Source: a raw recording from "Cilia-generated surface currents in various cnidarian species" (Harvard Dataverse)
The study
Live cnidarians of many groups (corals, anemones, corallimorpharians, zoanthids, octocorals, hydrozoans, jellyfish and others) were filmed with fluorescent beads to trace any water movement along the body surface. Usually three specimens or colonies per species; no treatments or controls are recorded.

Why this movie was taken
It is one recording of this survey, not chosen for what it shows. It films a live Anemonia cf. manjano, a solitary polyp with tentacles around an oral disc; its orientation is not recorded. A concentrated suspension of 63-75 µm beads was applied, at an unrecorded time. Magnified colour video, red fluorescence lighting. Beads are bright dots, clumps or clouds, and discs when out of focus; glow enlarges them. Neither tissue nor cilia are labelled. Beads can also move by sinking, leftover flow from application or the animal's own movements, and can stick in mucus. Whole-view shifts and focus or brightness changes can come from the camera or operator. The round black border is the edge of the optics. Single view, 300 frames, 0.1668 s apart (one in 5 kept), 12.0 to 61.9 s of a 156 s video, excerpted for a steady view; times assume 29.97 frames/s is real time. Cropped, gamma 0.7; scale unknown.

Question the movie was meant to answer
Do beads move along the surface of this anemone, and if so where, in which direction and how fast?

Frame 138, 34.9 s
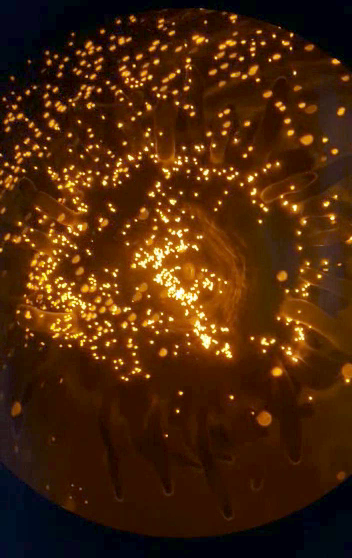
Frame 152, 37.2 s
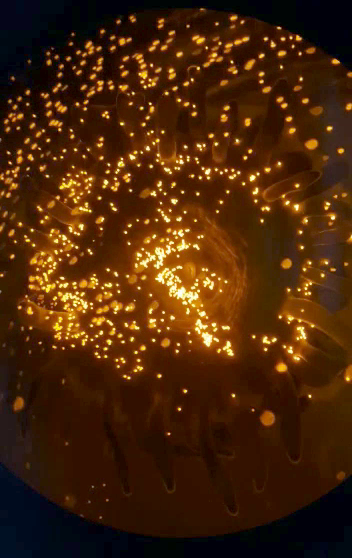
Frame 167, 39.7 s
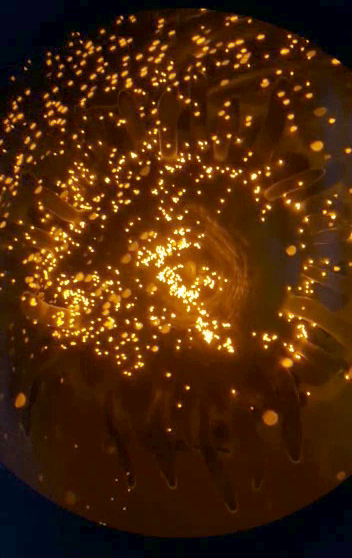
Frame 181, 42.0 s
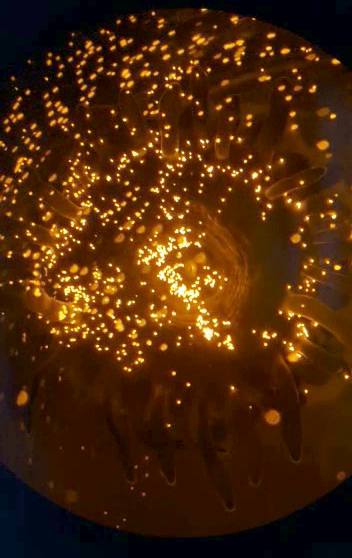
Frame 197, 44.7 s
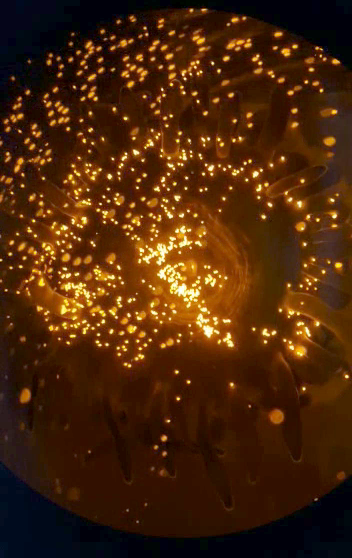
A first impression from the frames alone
Water at two heights over the disc runs in opposite directions. Seen: small sharp beads run from the upper loaded tentacles toward the mouth at roughly 2-3.5% of disc width per second, between attached beads that stay put. Large blurred beads above mostly move the other way, toward the upper crown and loaded flank, the fastest at about 4% per second. Inference: this is a vertical circulation cell rather than one cross-flow. From notes: black corals are reported to run inward and then outward by cilia. A ciliary loop is possible here, but slow convection in the dish would look the same. The blur gives distance from focus, not its sign, so 'above' rests on blurred beads passing over sharp tissue.

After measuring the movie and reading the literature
Two stacked, opposite water streams over an anemone
In one recording of one anemone, in-focus beads drift one way over the tissue while blurred beads crossing the same spots drift the opposite way; what drives this is untested, but its layout looks more like water overturning in the dish than a current made by the animal.

What cannot be tested comes first: there is no empty-dish, dummy or cilia-stopped film and no side view, so the cause of this flow is inferred. All of it comes from one recording of one animal.

The first reader's observation holds. Over the left and upper oral disc, small sharp beads slide down-right over tissue while blurred beads cross the same spots up-left. Of 104 outward tracks, 65 had an inward neighbour within 20 px at the same time, and in 61 of these 65 the outward bead was the blurrier. The split is not perfect: 15 of 141 sharp tracks go out and 6 of 30 strongly blurred ones go in. Typical speeds are 5.0 px/s in and 6.8 px/s out, against 0.38 px/s for long-lived disc beads.

A vertical turnover is reasonably supported. Four beads enter at lower left nearly in focus, turn and blur as they move up the image across the lower crown. A tilted focus would not put blurred and sharp beads side by side. That blurred means higher is inferred from their passing over sharp beads; nobody was followed round a full loop.

Two corrections. The pattern is already there in the first 60 frames. And the lower stream is toward the mouth only on its upstream side: 104 of 112 tracks upper-left and 49 of 50 lower-left head for it, but beyond the mouth 0 of 8 do. Eight tracks are few. The blurred stream is already running in the lower crown, outside the disc. This suggests water overturning through the field rather than a polyp pumping along its own radii. Against that simple picture, blurred tracks right of the mouth go up-right.

Replication is not established. The file labelled specimen 3 is specimen 1 played 3.5 times faster (r=0.99 in 6 of 6 frames). It does show both streams lasting to about 156 s on the #1 clock, which weakens, without excluding, leftover flow. It also makes real speeds unsafe. Specimen 2 shows water wrapping round the view and only weak opposed pairs (23 tracks).

The source paper says Anemonia showed no surface-associated flows; I found no stacked streams in the parts read, and its figures were unavailable. The nearest opened case, black corals, has sub-millimetre, mouth-anchored vortices with ciliary inhibition.

I commit to dish-scale overturning at about 60%, a ciliary loop at about 18% and leftover flow at about 15%. The useful message is practical: bead tracks here mix differently focused, opposed streams, and two archive files are one recording.

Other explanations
1. Ciliary loop of the animal, in over the tissue and back above (~18%). For: the direction on the upstream side; sharp beads close to tissue. Against: 0 of 8 lower-right tracks toward the mouth, blurred stream arriving from outside the disc, authors report no surface-associated flow in Anemonia. Deciding test: stop the cilia; not available.
2. Leftover flow from bead application (~15%). For: one-sided loading, unrecorded application time. Against: both streams last to the end of the fast copy and imaging is said to start once the water settled. Caution: inward medians are 4.0-4.8 px/s in main f120-300 and 2.6-3.9 later in the copy, but the trackers differ, so slow fading is not excluded.
3. Horizontal shear at one height or tilted focus (~5%). Against: 61 of 65 blur ordering within 20 px; 4 beads blur while turning.
4. Sinking, animal movement or camera drift (~2%). Against: opposite directions at once; attached beads slow. Beads are denser than fresh water (1.09 g/cm3), so sinking may add to one stream.

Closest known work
Nearest opened: PMC13319206 (opened in part). Black corals; cilia carry water up to the mouth and then laterally to the tentacles, with vortices of 0.25-0.53 mm, and cilia were inhibited as control. Same: recirculation above a polyp. Differs: small, mouth-anchored, cilia-proven; here it spans the view and has no control.
PMC13111671 (opened in part). Same data; inward and outward 'stellar' domains on other polyps, none in Anemonia. Differs: domains side by side on a surface, not stacked.
PMC7200650 (abstract only): ciliary vortices in Porites lutea with arrested cilia.
PMC6538919 (abstract only): convection followed from particle image shape; not cnidarian.
Left as new: only the description of opposed, differently focused bead streams over this one anemone, and that two archive files are one recording.

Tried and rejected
- #3 as replicate: rejected, same recording.
- All-round convergence on the mouth: not supported, on 8 tracks. The first late-time sector test gave near-zero radial speeds, swamped by tissue creep; it was redone with a 2 px/s floor.
- Fading: not seen, but not firmly excluded. Outward medians rise from 2.3 (f1-60) to 7.1 px/s (f241-300), with different beads sampled.
- Opposite-neighbour count without a speed floor: 724 of 1317 in #1 and 1442 of 2436 in #2, unspecific because creeping attached beads enter; not used as evidence.
- Camera drift and splices: brightness steady; frame-difference peaks every 60 frames look like compression (inference).
- Projection and excerpting: the image collapses depth, so height is inferred from blur; this could mimic stacking only if blur did not reflect depth. Keeping one frame in 5 moves beads ~1 px per frame, so direction is not aliased. No averaging was used in tracking. In the fast copy beads move further per frame, so its speeds may be biased low. The time base is uncertain 3.5-fold; scale unknown, so no um/s are given.
- My earlier 'about seven' turning beads could count some twice; reduced to 4.
- Failed scripts: checks.

